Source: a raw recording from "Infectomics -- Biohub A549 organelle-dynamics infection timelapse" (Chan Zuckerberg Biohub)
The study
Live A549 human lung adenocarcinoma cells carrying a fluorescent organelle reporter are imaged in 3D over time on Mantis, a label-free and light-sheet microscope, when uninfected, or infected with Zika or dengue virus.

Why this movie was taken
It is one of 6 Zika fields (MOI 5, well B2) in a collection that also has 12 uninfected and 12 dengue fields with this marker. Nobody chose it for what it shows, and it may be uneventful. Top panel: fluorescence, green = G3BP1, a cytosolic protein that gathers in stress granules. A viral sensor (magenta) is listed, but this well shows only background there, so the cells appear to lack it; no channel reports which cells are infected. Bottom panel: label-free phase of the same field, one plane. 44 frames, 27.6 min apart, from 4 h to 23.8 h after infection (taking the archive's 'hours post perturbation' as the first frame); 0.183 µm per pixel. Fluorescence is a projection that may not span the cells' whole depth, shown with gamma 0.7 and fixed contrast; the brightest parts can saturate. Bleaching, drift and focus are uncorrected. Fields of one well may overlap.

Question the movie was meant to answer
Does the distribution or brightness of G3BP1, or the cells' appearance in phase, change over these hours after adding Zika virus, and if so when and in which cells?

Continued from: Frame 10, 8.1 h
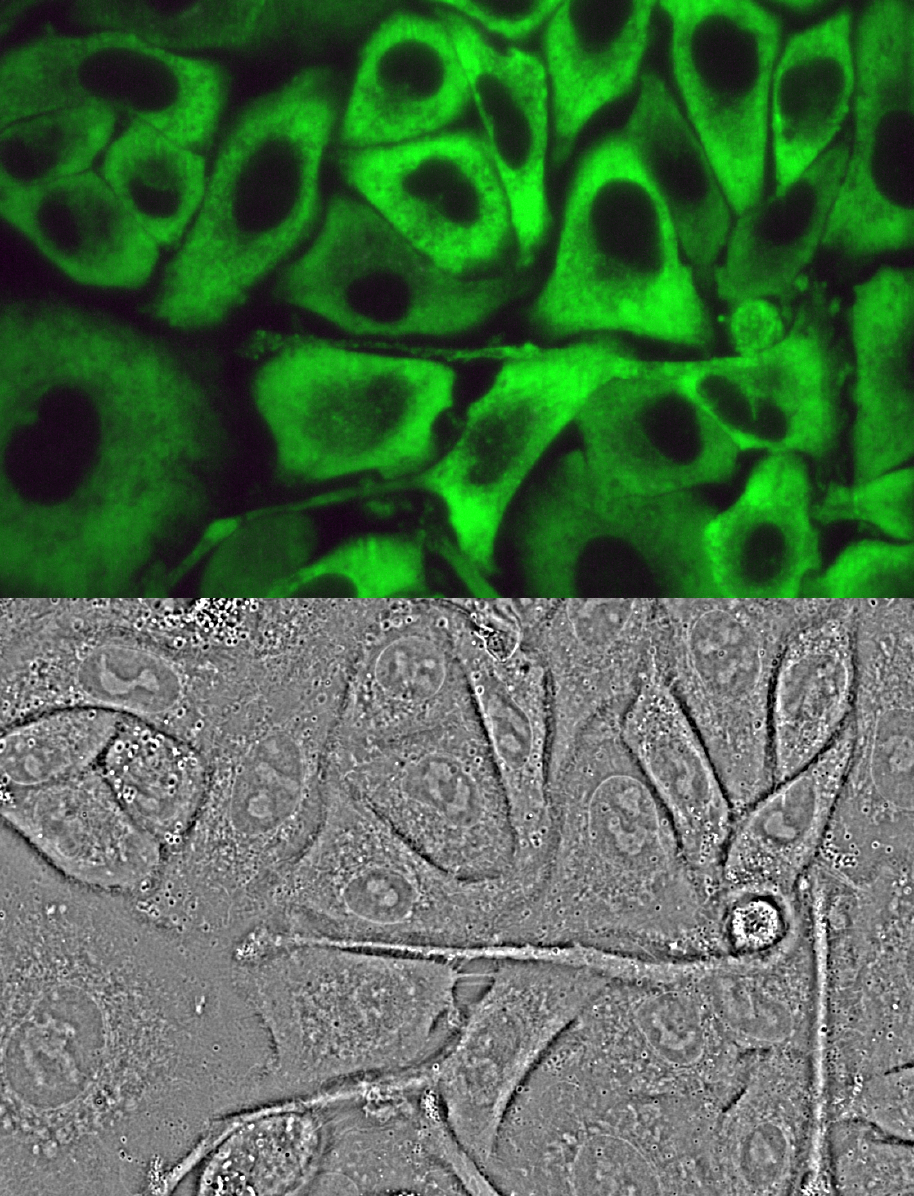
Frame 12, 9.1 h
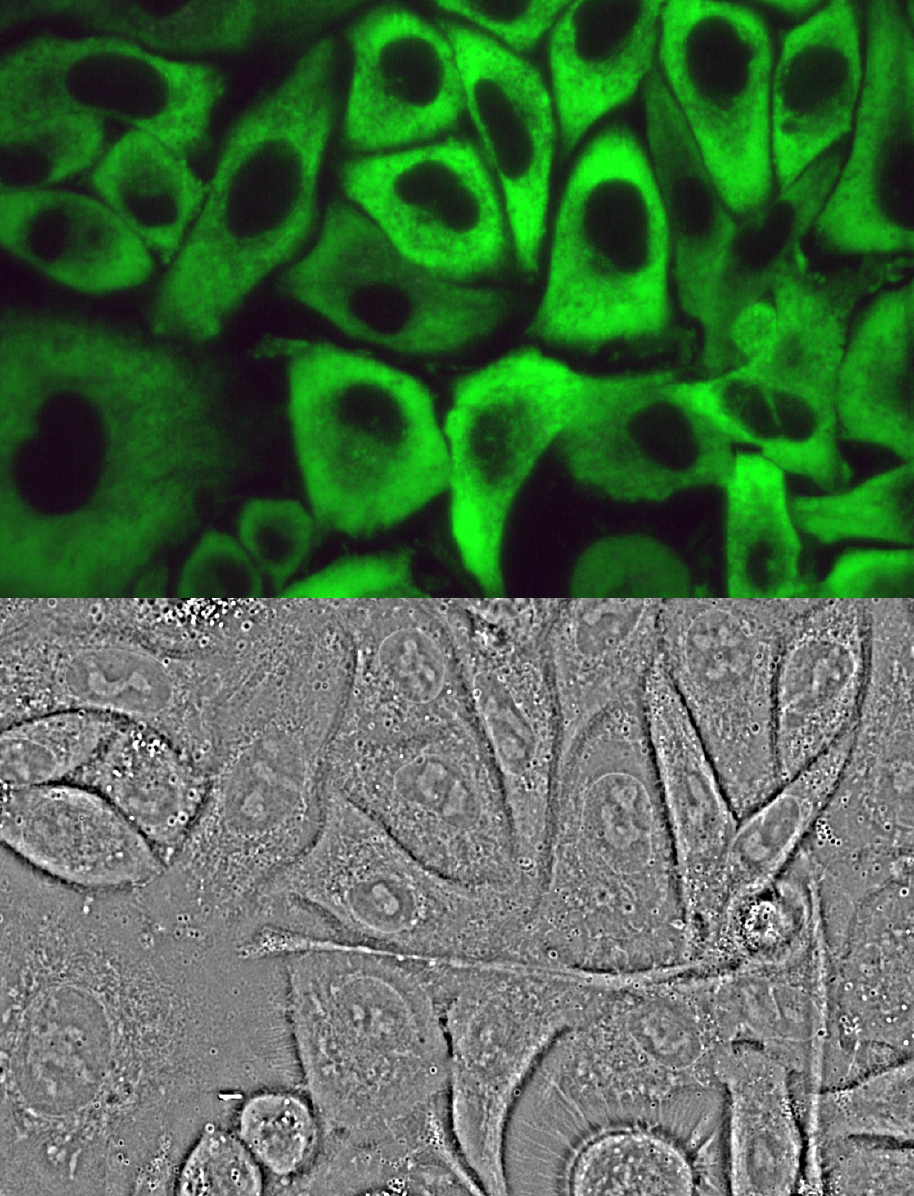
Two cells pass through different stages of mitosis, so proliferation continues at 9 h. Beside the very large cell, a rounded cell with G3BP1 throughout its interior divides into two between 8.1 and 8.6 h. By 9.1 h each daughter has a dark central region, showing that re-formed nuclear envelopes again exclude G3BP1. Meanwhile, a broad, dim cell at the lower edge, still flat with a distinct nucleus at 8.6 h, has rounded into a ball without nuclear exclusion. It has probably entered mitosis: cortical tension and adhesion loss draw in the body, while radial retraction fibres seen in phase mark its former footprint and can guide respreading.

The long-tailed cell has released its newer trailing process, and the oval cell now closes much of the gap between them. The lower ringed cell stays compact and irregular as neighbouring cytoplasm surrounds or overlaps it; engulfment cannot be established. Interphase cells still show diffuse G3BP1 with only sparse puncta, and no stress granule response.

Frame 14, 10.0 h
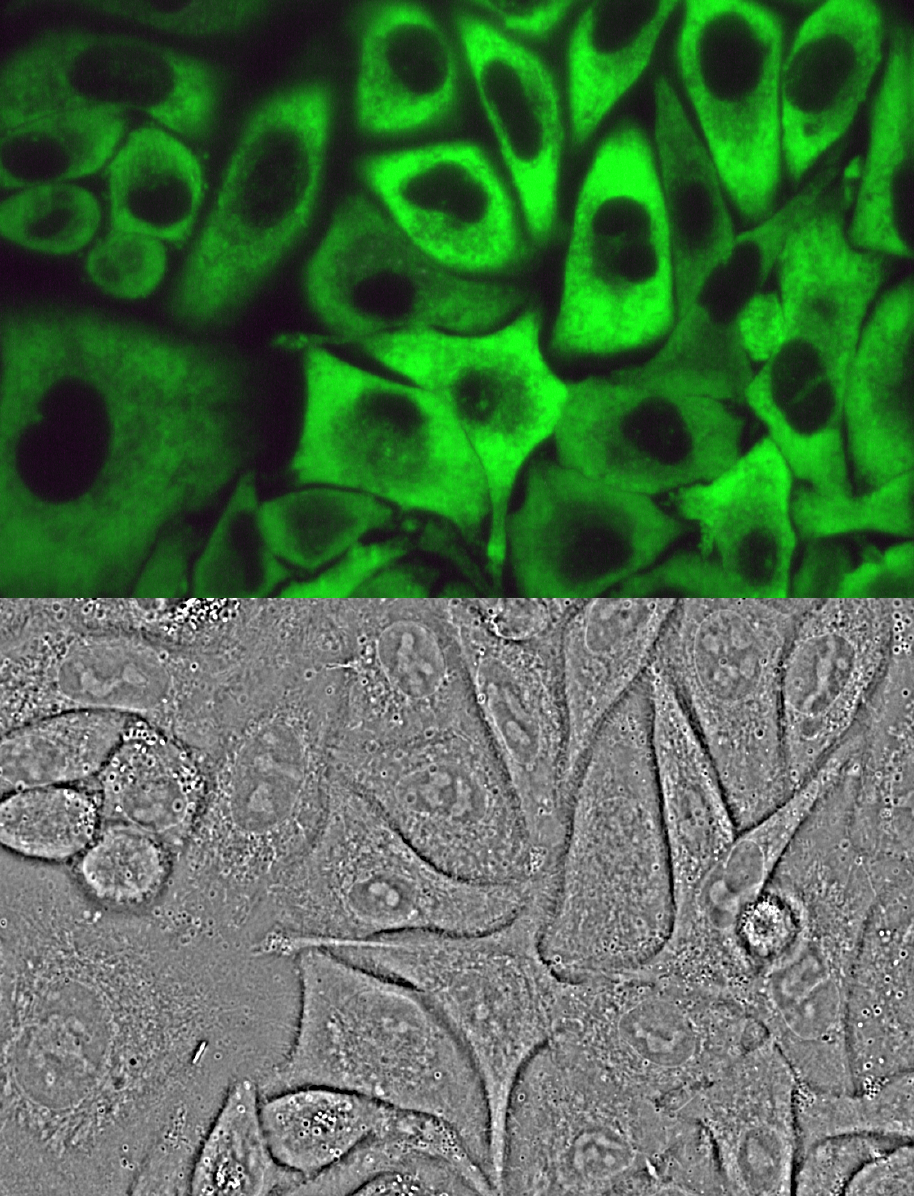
Proliferation continues. In the left-hand cluster, a spread oval cell with a nucleus rounds into a ball without nuclear exclusion at 9.5 h, then becomes two smaller cells by 10.0 h. A dark central region is clear in one and faint in the other, probably because its nucleus is still re-forming. The ball at the lower edge had already flattened into a cell with a single nucleus by 9.5 h, fitting rapid mitotic exit. No sister is evident, so division outside the field or failed division remains possible. The daughters beside the very large cell also respread.

The long-tailed cell spreads sideways along the upper edge of its oval neighbour, while its own rear stays drawn out as a tapered tail. The large bright triangular cell narrows and steepens as its nucleus gains a G3BP1-filled indentation and its nucleoli become indistinct. This may be contraction-driven folding or early mitosis, though greater thickness could also blur the nucleus in phase. The lower ringed cell remains compact, and no stress granule response appears.

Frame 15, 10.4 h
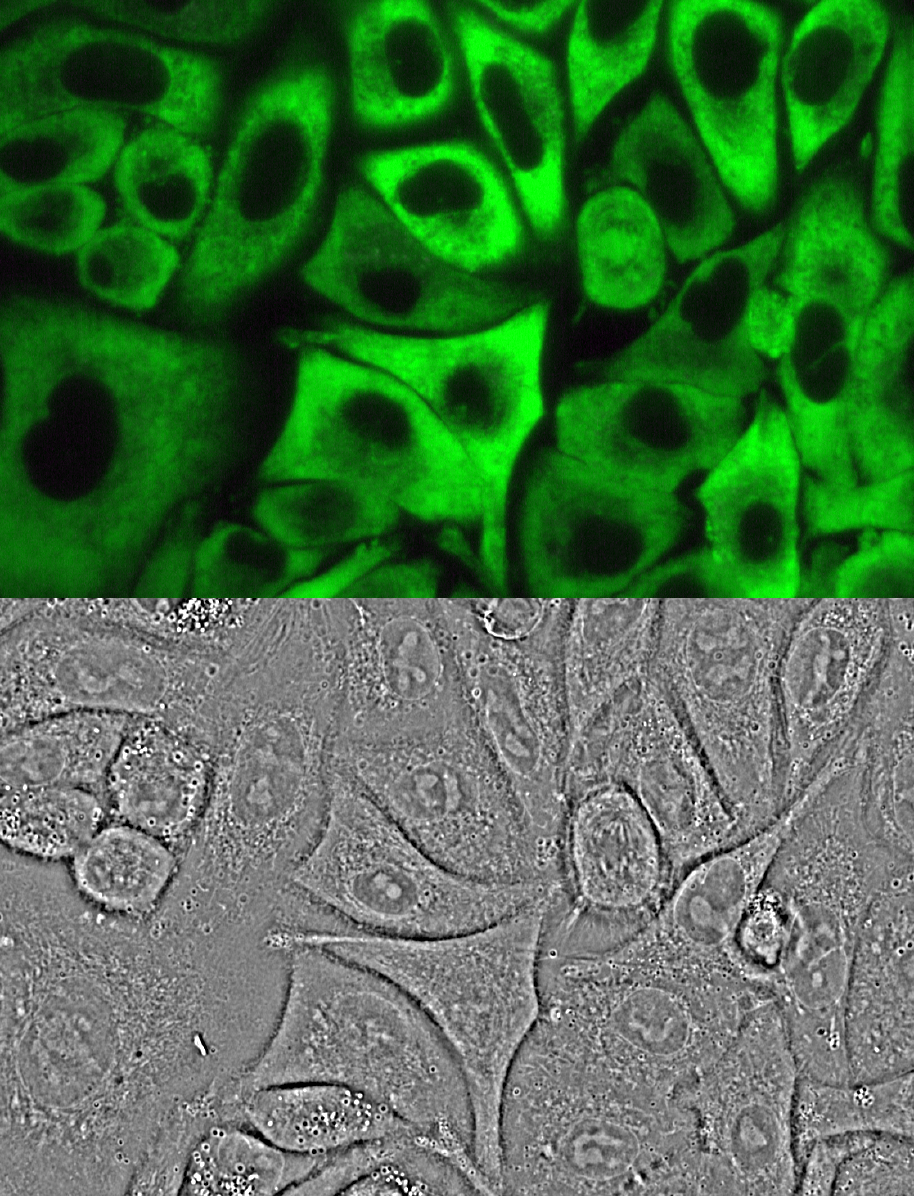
The large bright triangular cell has entered mitosis, settling the choice left open at 10.0 h: its steepening and blurred nucleoli were probably prophase. Within one interval it has lost its pointed ends and become a compact oval, and G3BP1 now fills the former nuclear space, as expected once the nuclear envelope breaks down. Internal banding, with darker arcs around a brighter centre, may reflect condensed chromosomes excluding G3BP1 in metaphase or early anaphase, but the stage is uncertain. Its dimmer signal may reflect its height rather than protein loss. Thin fibres at its base probably mark remaining adhesions.

Its neighbours claim the vacated ground: the narrow cell beside it broadens, and the dim triangular cell next to the lower ringed cell extends a low lamella beneath it while its nucleus becomes wider. The cell with the folded nucleus stays on the far side of the ringed cell. In the left-hand cluster, the smaller daughter now shows clear nuclear exclusion, supporting envelope re-formation. The lower ringed cell stays compact, and G3BP1 forms no stress granules.

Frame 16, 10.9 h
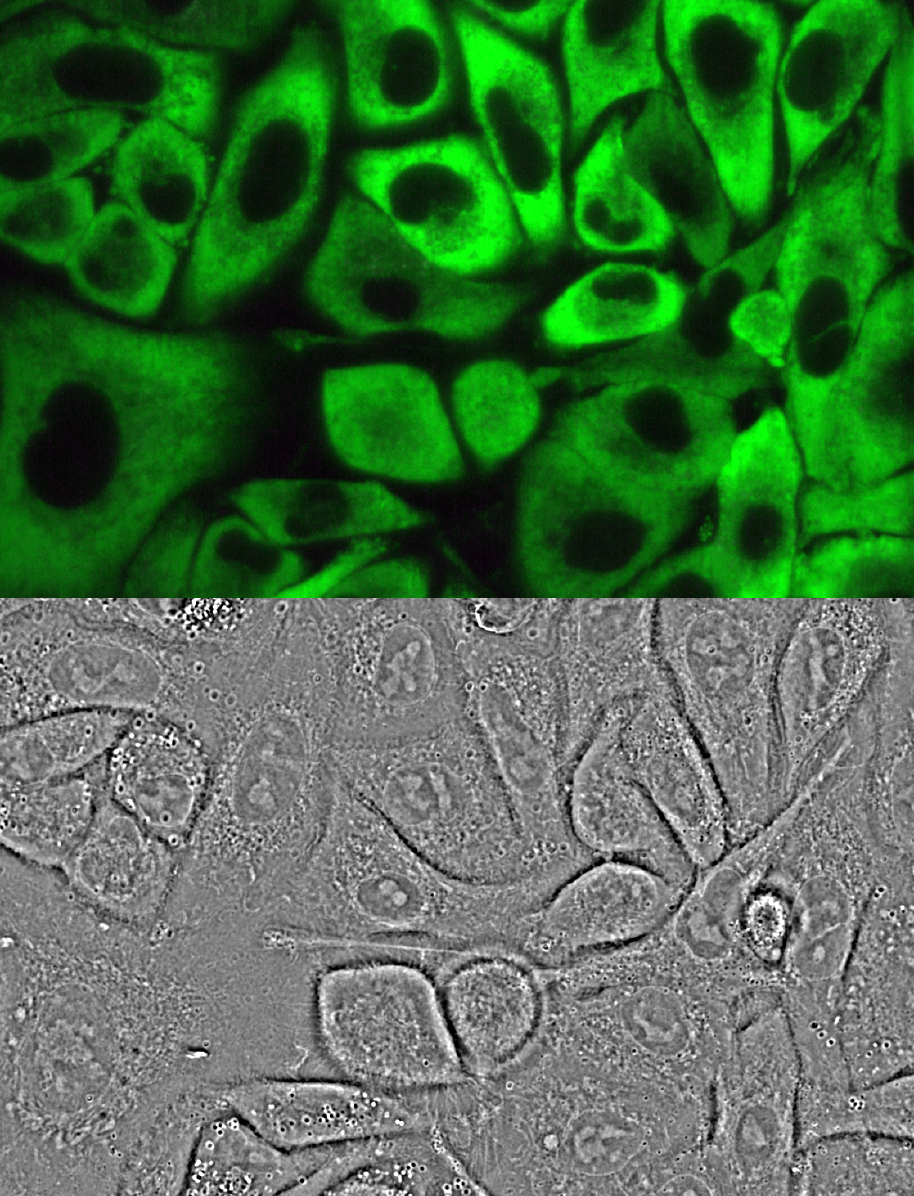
The large, bright former triangular cell has divided within one interval. Its two daughters, still close together, each show a curved, G3BP1-free nucleus near the division plane, so nuclear exclusion has already returned. The nuclei are indented on the sides facing away from each other, probably where the spindle poles and centrosomes lay. Their separation along the axis of the paired dark arcs at 10.4 h makes anaphase the likelier stage for that frame. Both daughters are brightening and starting to respread.

The oval and long-tailed cells have meanwhile rounded together in the middle of the field, and G3BP1 now fills their nuclear regions, although one retains a faintly dim centre. Near-synchronous mitotic entry is likely, perhaps because they are sisters born before imaging began, but their divisions must confirm it. The long-tailed cell's withdrawn arm exposes a thin strand that is older than its rounding: the cell with the folded nucleus left it there as a trailing process by 8.1 h. Smooth outlines argue against blebbing death. The lower ringed cell stays compact, and no stress granules form.

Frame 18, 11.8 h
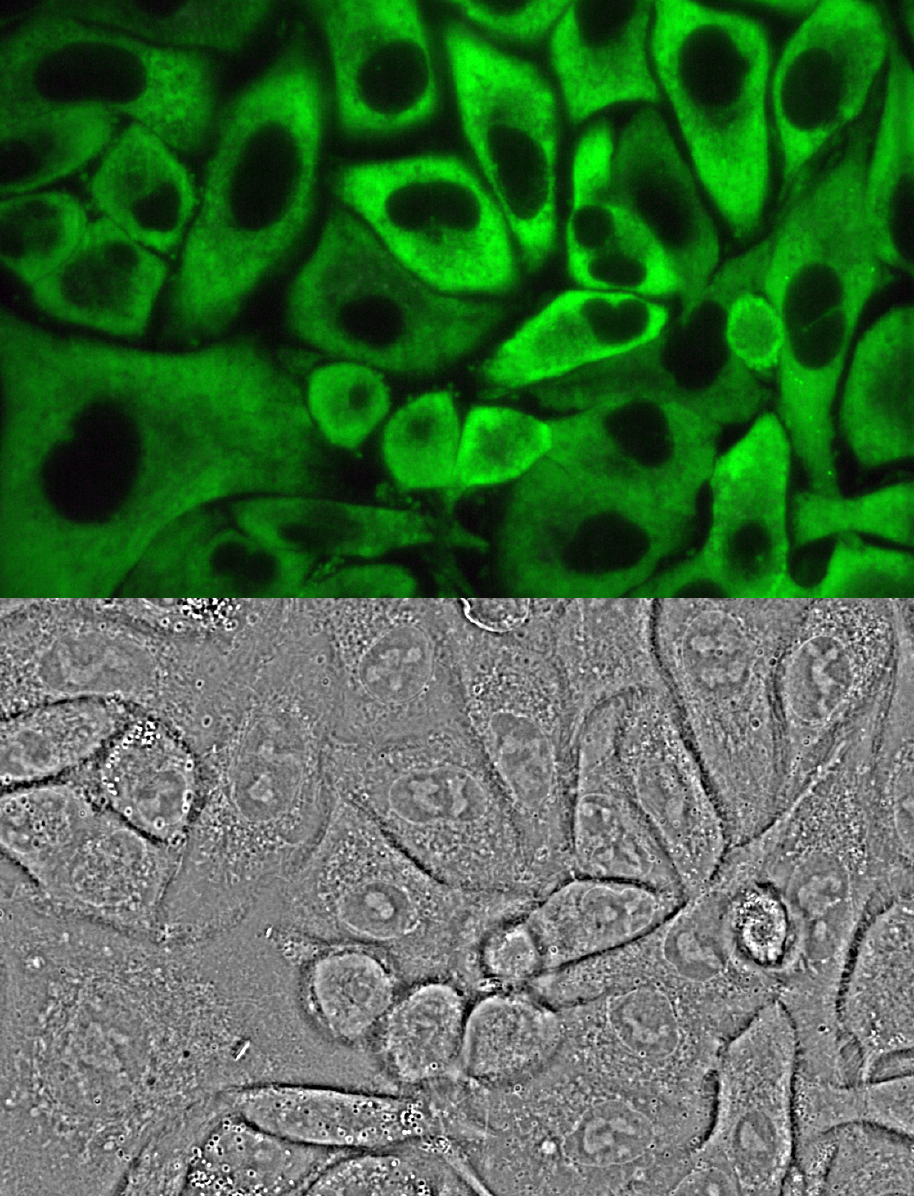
Both middle cells have divided, confirming the near-synchronous mitosis inferred at 10.9 h. The right-hand cell was slightly ahead: by 11.4 h it had split into two balls while its neighbour was still pinched by a cleavage furrow, probably an actomyosin ring. By 11.8 h phase shows four compact daughters. Three have G3BP1-poor centres, fainter in the brightest one, as expected while nuclei re-form. The fourth lies against the tip of a bright neighbour, where the projection does not resolve it. Beaded G3BP1-containing remnants around them are probably retraction fibres. The very large cell advances into the vacated gap.

The former triangular cell's daughters respread. The lower elongates around a heart-shaped nucleus; the upper's curved nucleus now appears as two lobes, probably a bent nucleus seen in section.

Bright puncta scatter in the cell beside the ringed cell at 11.4 h but mostly disappear by 11.8 h, so they do not establish a stress granule response.

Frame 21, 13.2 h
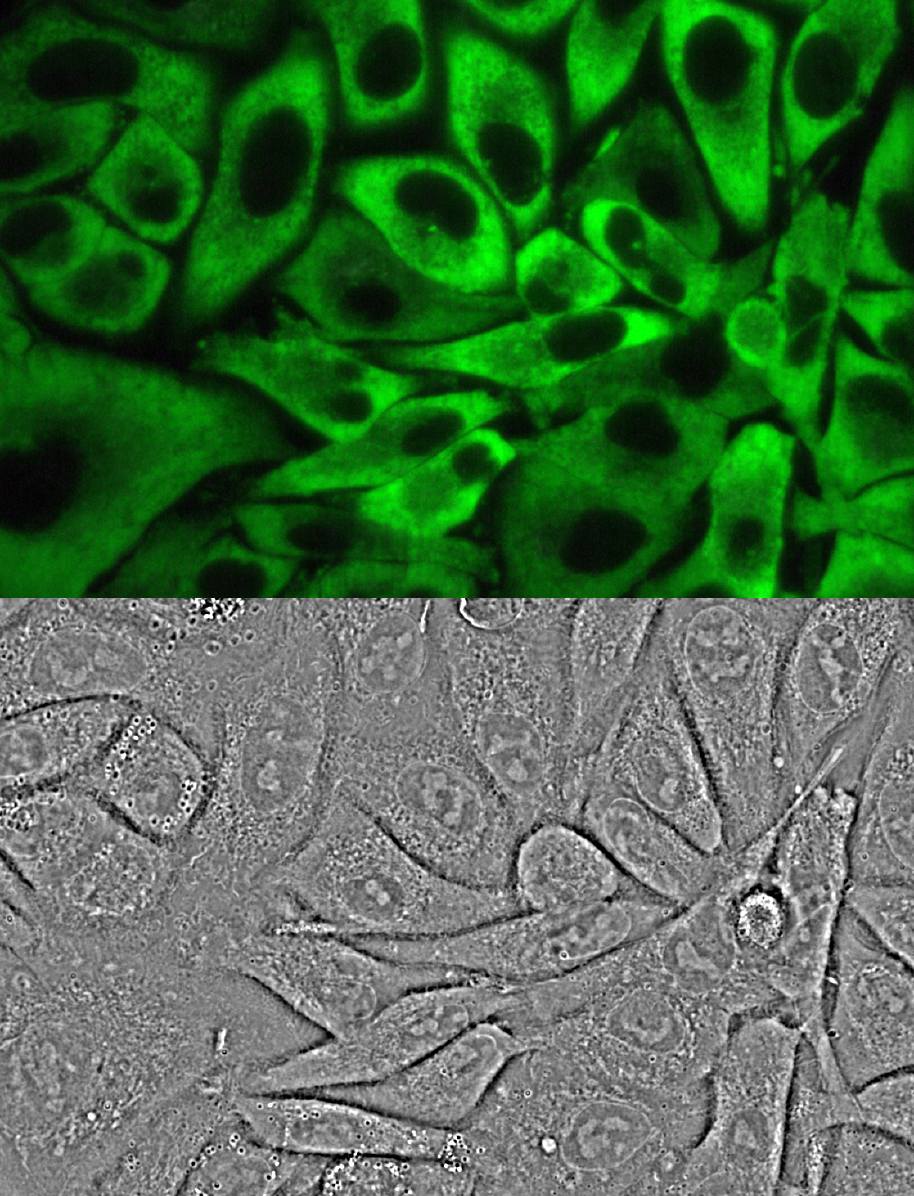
The four daughters of the paired middle divisions leave mitosis and return to interphase shape, apparently by rebuilding adhesions and extending actin-driven protrusions. Three change from balls into elongated cells with clearer G3BP1-free nuclei, spreading into ground the very large cell gives up as its nucleus shifts away. The fourth, hidden at 11.8 h, emerges at its bright neighbour's tip by 12.3 h, then broadens above it as a polygonal cell with a less distinct nucleus. Each recovers within about 1.5 h. At the right edge another cell rounds by 12.3 h and is replaced by two smaller cells by 12.7 h, so divisions go on.

Among the former triangular cell's daughters, the lower one's heart-shaped nucleus becomes oval, and the upper one's two nuclear lobes become visibly connected at 12.7 h, supporting one bent nucleus.

Between 12.7 and 13.2 h, the long cell with the folded nucleus abruptly retracts its upper end, narrows and steepens, leaving a thin strand. Its nucleus crumples along the fold, probably from adhesion loss under tension. The ringed cell stays round. G3BP1 remains diffuse, with no stress granule response.

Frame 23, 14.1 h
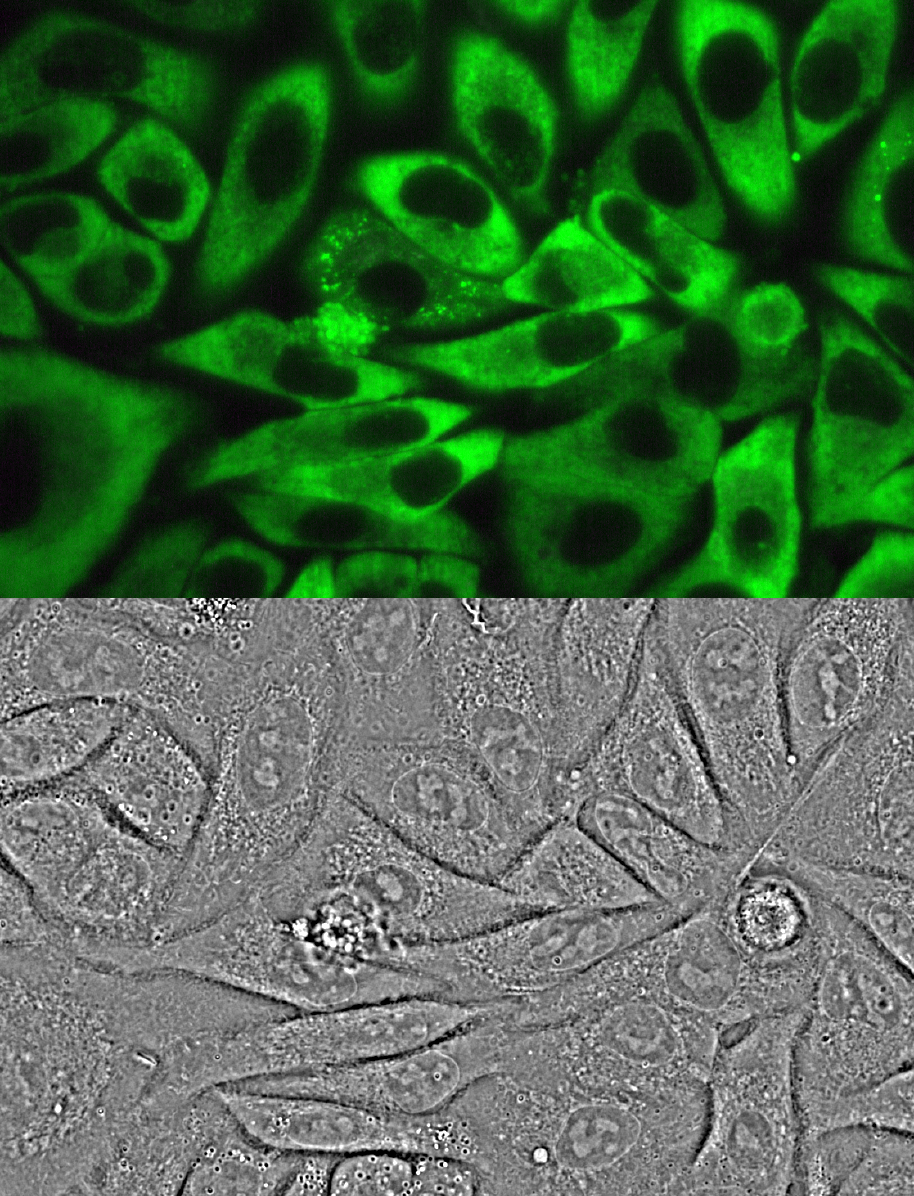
One dim cell in the middle of the field shows the strongest candidate stress granule response so far. Its G3BP1 was smooth at 13.2 h, gathers into many puncta through the cytoplasm by 13.7 h, and remains punctate at 14.1 h. The puncta persist, unlike those at 11.4 h, and show no matching signal in the viral-sensor channel, unlike this cell's early perinuclear vesicles, which favours condensation. Stalled translation, perhaps through PKR, could release the mRNAs that nucleate them, but nothing here shows that this cell is infected. It stays spread, with a clear nucleus. The right-edge cell also gains a few larger puncta by 13.7 h, while most neighbours remain diffuse.

The long cell with the folded nucleus has left its site by 13.7 h, so its retraction at 13.2 h probably preceded detachment; a thin strand remains. A blebbed mass already hovers in phase at 13.7 h, without distinct G3BP1, between that site and the punctate cell. By 14.1 h it has moved about 34 µm farther from the site and lies, bright with G3BP1, over the punctate cell's lower margin. It is probably that detached cell drifting, possibly dying, although its release was not captured. The ringed cell blebs, then smooths and enlarges, still rounded.

